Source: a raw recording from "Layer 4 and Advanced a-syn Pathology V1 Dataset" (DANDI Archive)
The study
Alpha-synuclein preformed fibrils, which seed Lewy-like aggregates, were injected into mouse primary visual cortex (V1), and neuronal calcium was imaged there in vivo months later. The file does not say whether this mouse got fibrils or was a control.

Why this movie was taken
It is one of many recordings collected to follow V1 activity at a late stage after injection; nobody chose it for what it shows. Live Thy1-jRGECO1a mouse 1229, 12 months after injection, in a visual stimulation run (DG, read as drifting gratings; stimulus times not stored). Two-photon imaging of jRGECO1a, a red calcium indicator in excitatory neurons that brightens when they fire and does not label aggregates. Left: fluorescence, fixed contrast. Right: same field, rise above each pixel's 30th percentile in this clip, 0% (black) to +30% (white); fine speckle is noise, embossed edges are tissue motion. The clip covers 0 to 59.6 s in 150 frames, about 0.4 s apart, each averaging 4 raw frames (434-1033 of 1500, 10 per second). Frames were rigidly aligned and smoothed in time and space, so brief events are blurred. Scale not recorded; the view may be rotated or mirrored.

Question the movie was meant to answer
Which cells or regions, if any, change in calcium signal during this run, when, and are changes shared or separate?

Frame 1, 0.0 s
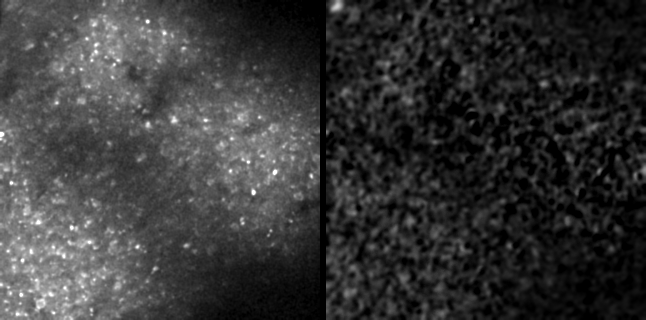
The excitatory neurons of this mouse's primary visual cortex sit in a dense mesh of dendrites and axons, all carrying jRGECO1a. When such a neuron fires, voltage-gated channels let calcium in; the indicator binds it and brightens within tens of milliseconds, then dims over a few hundred milliseconds as pumps clear the calcium (PMC4846379, PMC6181368). In healthy mouse V1, drifting gratings drive sparse sets of neurons, each tuned to orientation and direction, while arousal and locomotion can raise activity across many cells together. The run tests whether this responsiveness appears 12 months after injection, when seeded alpha-synuclein, if this mouse received it, could have altered synapses and excitability.

At this moment the network is quiet but not fully at rest: a weak, diffuse elevation of about 3% lies under the speckle, with no clear cell-shaped response and only one small raised patch at the extreme edge of the field. Labelled tissue forms bright territories divided by dimmer bands, probably shadows of overlying vessels or uneven expression and illumination. The many steady bright points need not be active cells; in other work jRGECO1a accumulates in lysosomes, giving calcium-independent puncta (PMC4846379). Paired crescents beside the dark central spots suggest slight tissue displacement rather than firing.

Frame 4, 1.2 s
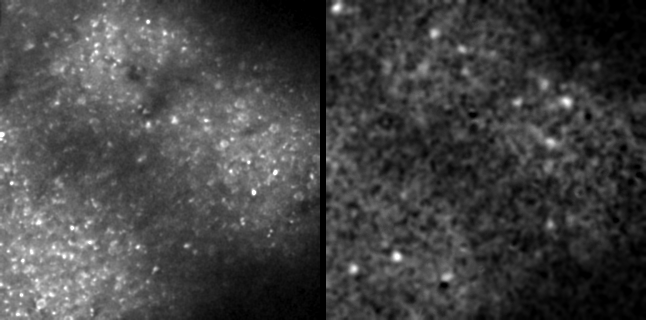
A sparse set of excitatory neurons has begun to fire, each on its own schedule. Calcium rises first at one compact spot in the brightest labelled territory by 0.4 s, and a neighbour joins at 0.8 s. By 1.2 s the first is fading while several more have brightened, most of them in the territory across the dim band and one or two in the third. These spots are probably cell bodies or thick dendrites in cross-section, mostly separated by tissue that stays near baseline. One spot in the first territory is paired with a dark one, so it may be displacement rather than firing.

Beneath them, the mesh of dendrites and axons also lifts faintly across the labelled territories, mostly by 0.8 s. That weak shared rise could reflect common synaptic input or arousal, though a small shift in focus could mimic it. The staggered peaks suggest separate activity on top; without stimulus times, evoked and spontaneous firing cannot be told apart.

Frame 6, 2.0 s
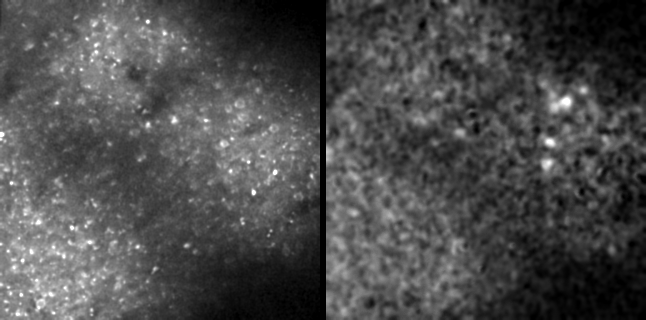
Activity has narrowed to a local group of excitatory neurons in the territory across the dim band. Calcium there climbs further and spreads to adjoining spots, peaks in the brightest ones around 1.6 s, and is only partly cleared by 2.0 s. One member of the group, faint at 1.2 s, rises later and holds. Overlapping but staggered time courses suggest neighbours sharing input, perhaps with similar tuning, each firing for a different length of time; several spots could also be processes of one cell.

The spots in the brightest territory have nearly vanished by 1.6 s, as expected after short bursts whose calcium is quickly pumped out. The paired bright and dark spot fades together, which strengthens the displacement reading.

By 2.0 s the mesh in that same territory has lifted diffusely although its discrete spots are quiet. Weak activity across many axons and dendrites could do this, as could a slight focus change, so spots and mesh are not rising in step.

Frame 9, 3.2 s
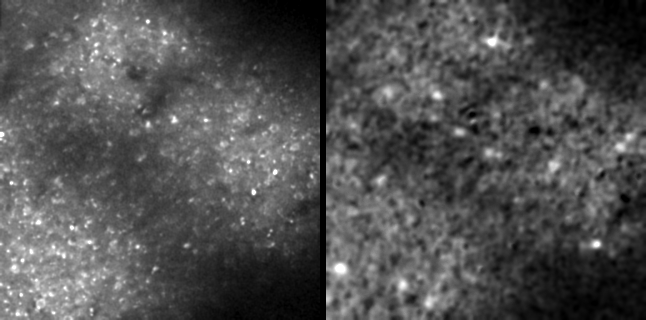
The sparse activity changes hands: the local group falls silent and a different, widely scattered set of excitatory neurons fires. Calcium in all the earlier spots drops to near the level of the surrounding mesh between 2.0 and 2.4 s. Pumps clear it fast enough for that once firing stops, and so synchronous an end would fit loss of shared drive. The mesh around the group and in the third territory dims in the same step, but in the brightest territory it goes on rising slightly to about 12%. A uniform focus change would not divide the field this way, so regional loss of input is more likely.

The new spots climb together through 2.8 and 3.2 s in all three labelled territories. One in the brightest territory and one near the far edge, already faint at 2.4 s, lead; the others are clearest at 3.2 s. One lies in or right beside a member of the old group, perhaps the same neuron firing again. Distant cells rising together could share tuning or a common arousal input, but a grating change cannot be confirmed. The mesh recovers alongside them in the two territories where it had dimmed, and by 3.2 s all three are raised by 10 to 12%.

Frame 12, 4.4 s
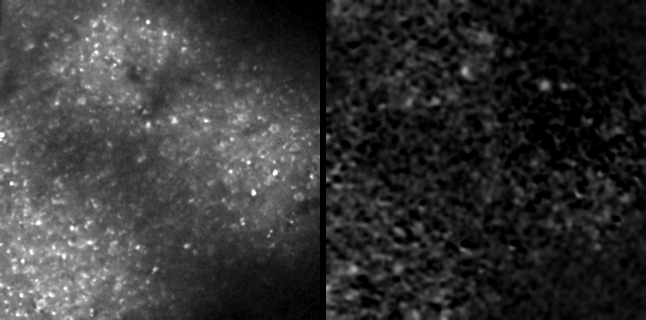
The shared rise collapses and the network settles back toward rest, but a few excitatory neurons keep their own timing. The scattered set does not end together: about half of it is already dimming at 3.6 s, while the others, including the two that led at 2.4 s, hold their level. Most are nearly gone by 4.0 s and the two leaders by 4.4 s, as expected when firing stops and pumps clear the calcium. Meanwhile, late starters appear: by 3.6 s one spot brightens in a territory where others are fading, and a close pair brightens near the edge of another. The first is weaker at 4.0 s and lost by 4.4 s. The pair stays bright through 4.0 s and still glows at 4.4 s; its two spots rise and fall together here, so they may be parts of one cell or neighbours sharing input.

The mesh dims field-wide in two steps after 3.6 s, from about 10% to 3%. This probably reflects waning common input or arousal, but fine embossed edges suggest tissue movement contributes. The pair standing out against this fall argues for separate local firing.

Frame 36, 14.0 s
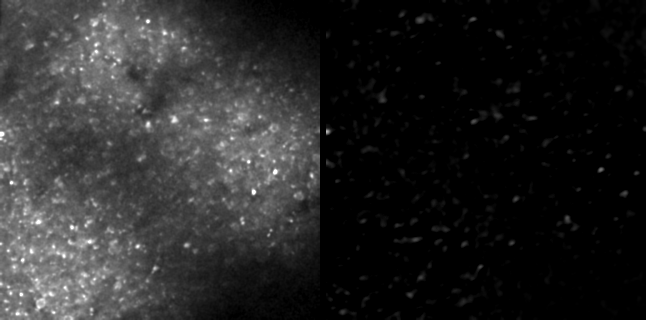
Two more network-wide rises sweep through the cortex and collapse, and individual neurons keep their own timing, several of them firing as the shared activity falls. The mesh reaches baseline by 5.2 s, climbs from 6.0 s to about 10% at 6.8 s, stays high until 8.0 s and is at its lowest at 10.0 s. It climbs again from 10.8 s to about 9% at 11.6 s and has collapsed by 13.6 s. With the rise at 3.2 s that makes three peaks 4 to 5 s apart, so a repeating drive such as the gratings is possible, as is arousal. The dim bands rise about as much as the bright territories, as labelled mesh would, while the steady puncta keep nearly the same contrast, so focus change is unlikely to be the main cause.

A cell in the third territory fires alone at 5.2 s. As the first rise ends, several cells in the third and brightest territories peak together at 8.0 s. A neuron below the territory across the band peaks at 11.2 s with the mesh, and a cell in the dim band at 12.4 s. The clearest is a neuron near the far edge: it peaks at 9.2 s and again 4 s later at 13.2 s, nearly 50% above baseline and outlasting the mesh. Its ring-shaped outline suggests a cell body with a dark nucleus, which supports genuine, separate firing.

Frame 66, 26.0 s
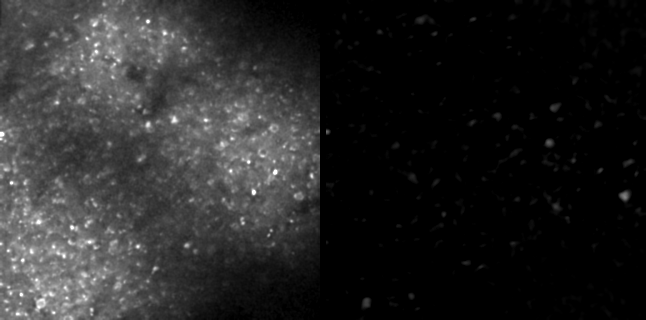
The shared activity keeps returning, at 14.8, 19.6 and 22.4 s, with weaker swells at 17.6 and 24.4 s, and individual excitatory neurons fire before, during and after these rises. The mesh reaches about 7 to 8% in each large episode and is near baseline at 18.8, 21.2 and 26.0 s. Such regular return fits a repeated input better than occasional arousal, although without stimulus times the gratings cannot be named as the cause.

The edge neuron fires again at 17.2 s and at 25.2 s, so its peaks at 9.2, 13.2, 17.2 and 25.2 s fall at multiples of 4 s. It stays raised to 26.0 s after the mesh has faded. A cell at the border of the brightest territory fires at 14.8 s with the mesh, while one in the third territory peaks at 20.4 s as the mesh falls.

The strongest burst comes from a cell across the dim band. At 21.6 s it is already nearly 60% above baseline, with two weaker neighbours and the mesh barely raised; it reaches about 70% at 22.0 s and is lost by 22.8 s, fitting prompt calcium clearance. Its ring-shaped outline marks a cell body with a dark nucleus. A ring-shaped cell in the brightest territory glows faintly around 25 s. Repeated firing shows that these cells still respond, but not to what.

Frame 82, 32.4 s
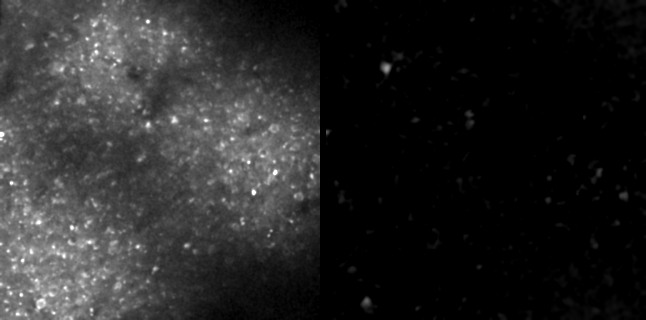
The cortical network goes through two shared rises, and in the second the labelled territories do not peak together. The first lifts from 26.4 s, led by a compact spot across the dim band, and is highest at 27.2 s, about 7%. It ends first across the band, back at baseline by 28.0 s, while the brightest territory and the dim band are still partly raised. A cell in the third territory then fires from 28.4 to 29.2 s with the mesh low.

The second rise builds from 29.2 s. At 30.4 s activity concentrates in the territory across the dim band, where two compact spots, probably neurons, stand out and last to 30.8 s. By 31.2 s those have largely faded and that territory's mesh is falling, while several spots and the mesh in the brightest territory are at their height, about 9%. A uniform focus change would not easily make this handover, so local input or recruitment probably contributes, though tissue tilt remains possible. Whether one region drives the other cannot be told.

By 32.0 s the mesh has collapsed. A neuron in the third territory, faint then, brightens at 32.4 s, and the ring-shaped cell in the brightest territory, seen around 25 s, glows again now that the mesh has gone. Individual firing thus outlasts the shared episode, and the edge neuron is only weakly raised.

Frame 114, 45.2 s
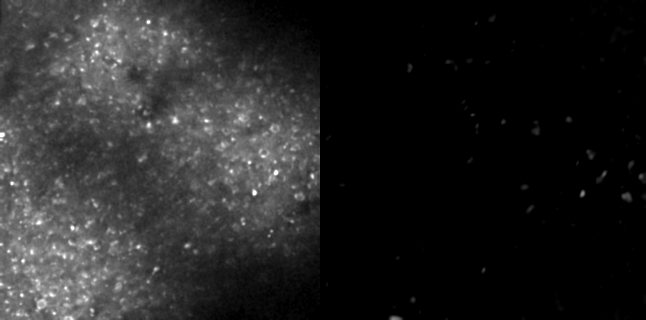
The network passes through four shared rises, at 33.6, 35.2, 39.6 and 43.6 s, each with different leading neurons and with near silence at 37.2, 41.6 and 45.2 s. At 34.0 s two compact spots across the dim band lead. The second rise follows only 1.6 s later and starts mainly in that same territory, where the mesh is far more raised than in the brightest one at 34.8 s; a cell at the border of the third territory and an elongated profile across the band are then very bright.

The clearest separate firing comes next. A neuron across the band reaches about 50% above baseline at 36.8 s while the mesh is falling silent, and a neighbour joins at 37.2 s. The ring-shaped cell that burst at 22.0 s fires again at 38.0 s. By 39.6 to 40.0 s several cells in the third and brightest territories are active together and outlast the mesh.

Scattered cells are still weakly raised at 40.8 s, and at 42.0 s two others lead in and beside the territory across the band. Several neurons are very bright at 42.8 to 43.2 s, one of them weaker at 40.8 s; most fade by 43.6 s while the mesh stays high, and different spots in the brightest and third territories dominate at 44.0 s. Firing therefore rotates within and between episodes. Many of the spots left at 45.2 s flank steady bright puncta, suggesting slight displacement rather than continued firing.

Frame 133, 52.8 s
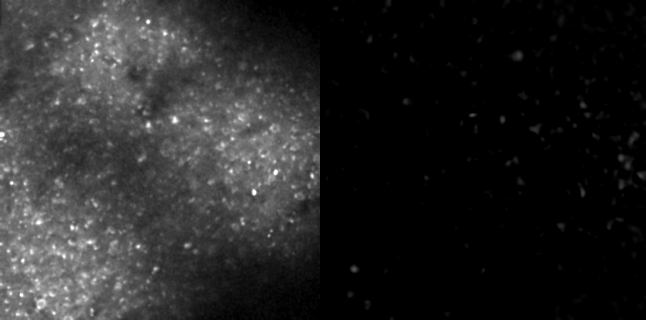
The network goes through two shared rises, about 4 s apart, each with different leading neurons, and is near rest again by 52.8 s. The first begins a little earlier in the territory across the dim band at 46.0 s, is field-wide by 46.4 s and lasts to 48.0 s. A cell in the brightest territory, about 50% above baseline at 46.8 s, and another at the border of the third, nearly 60% at 47.2 s, dominate it. As the mesh fades, two neighbouring spots, probably neurons, stand out across the band at 48.4 s and are mostly gone by 49.2 s. By 50.0 s the field is almost silent.

The second lifts from 50.4 s and peaks at 51.2 s. It seems to appear first across the band, but measured from the preceding trough the territories rise together, so no regional start can be claimed. At its height the brightest-territory cell that led the first rise fires again, with another in the dim band. The first has dimmed by 51.6 s while the second stays bright, so their bursts end independently.

As the mesh collapses, the ring-shaped cell in the brightest territory peaks at 52.0 s, and a compact cell there glows at 52.4 s and faintly at 52.8 s, so individual firing again outlasts the shared rise.

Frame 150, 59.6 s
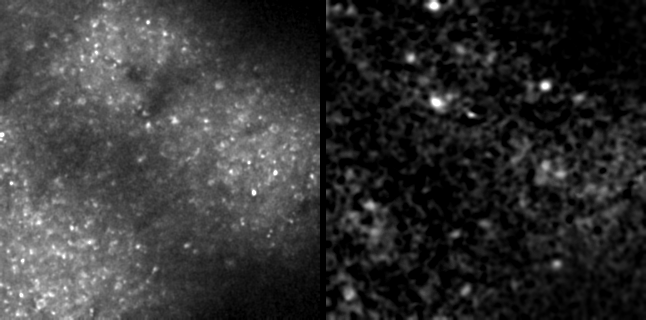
The network ends the clip with one weak and one stronger shared rise, the latter still under way, with different excitatory neurons taking turns as leaders. The weak lift, strongest across the dim band, peaks at 54.0 s, just after one neuron there fires at 53.6 s. It is nearly gone by 55.2 s, when a neuron at that territory's margin brightens and stays active to 56.0 s; near silence follows at 56.4 s. The mesh then lifts across the field from 57.2 s and is highest around 58.4 s. A compact spot across the band, with faint thin extensions at 58.0 s, is brightest at 58.4 to 58.8 s and mostly cleared by 59.2 s, probably a cell body or dendrite whose calcium is quickly removed.

A neuron at the margin strengthens to 59.2 s and holds, now visible as a round body in the fluorescence, while another beside the third territory is still climbing at 59.6 s. By then the mesh has receded most in the dim band, favouring local activity over focus change alone. Across the run, shared and separate activity coexist, and both keep returning on a cycle of about 4 s. That suggests pacing by the stimulus, although no single grating can be matched to a response and no alpha-synuclein effect can be assigned.

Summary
Excitatory neurons in this mouse's V1 report firing through jRGECO1a, which brightens as calcium enters and dims as pumps clear it. Two kinds of activity overlapped. Weak rises, up to about 11%, spread through the mesh of axons, dendrites and cell bodies, while sparse spots, probably cell bodies or dendrites, brightened by 20 to 70% on their own schedules. A local group across the dim band peaked at 1.6 s, then gave way to a scattered set at 3.2 s. Shared rises recurred throughout, including at 3.2, 6.8, 11.6, 14.8, 19.6, 22.4, 27.2, 30.8, 35.2, 39.6, 43.6, 47.6, 51.2 and 58.4 s, with near silence between many of them (10.0, 26.0, 37.2, 45.2, 50.0, 56.4 s). Peaks and troughs both drift down through the minute, so slow bleaching probably adds to the late quiet. Leading cells changed from one episode to the next, and some fired before a rise or outlasted it. The shared rises and many single cells return on a 4.0 s cycle, so a repeating visual input probably paces much of the activity, with arousal possibly adding to it. The network therefore remains active and resets quickly.

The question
The movie answers this in large part. Calcium changes in scattered neurons and in the surrounding mesh, and changes are both shared and separate. Shared rises are largest at 3.2, 6.8, 11.6 and 14.8 s. Separate firing shows at 5.2 s (one cell as the mesh falls silent), 13.2 s (the edge neuron outlasting the mesh), 21.6 s (a ring-shaped cell nearly 60% up while the mesh is barely raised) and 36.8 s (a neuron about 50% up in a silent field). The handover between territories from 30.4 to 31.2 s shows that regions need not peak together. Steady puncta keep their contrast while the mesh swings, and the swings scale with local fluorescence, so focus change or stray light is unlikely to be the main cause; movement still limits trust in crescents beside puncta, as at 45.2 s. The 4.0 s cycle points to stimulus pacing, but without stimulus times or treatment, neither tuning nor alpha-synuclein effects can be identified.

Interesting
First, activity keeps a 4.0 s clock. Among some 530 local events at 120 sites, repeats at the same site cluster at 4.0 s far above chance. Two other grating runs, one from this mouse and one from another, show the same period; a third mouse's run shows at most a hint, and two spontaneous runs show none. Grating cadence is the likely cause. Confidence is high for the pattern, moderate for its cause, since the spontaneous runs came a month earlier and the dim corners of this field also brighten late in each cycle, which could be stray display light. Stimulus logs would settle it, with pupil and running records and a calcium-independent reference fluorophore.

Second, cells seem to take different phases of that cycle. The mesh peaks mostly about 3 s into each 4 s block of clip time; a brightest-territory cell fires at 0.8, 4.8, 8.4, 12.4, 24.4, 40.4, 44.4 and 52.4 s, and the edge neuron at 9.2, 13.2, 17.2 and 25.2 s, as the mesh falls. These could be responses to different parts of a trial, such as onset and offset, and skipped cycles could reflect direction tuning. Confidence is moderate. Sorting responses by trial time and grating direction would test this.

Third, activity sometimes begins or peaks in one territory before another, clearly at 30.4 s and slightly at 46.0 s, although over the whole clip the average lead is under 0.1 s. Local recruitment is possible, but tissue tilt is too, so confidence is low. Faster multi-plane imaging with lag analysis over many episodes would help.

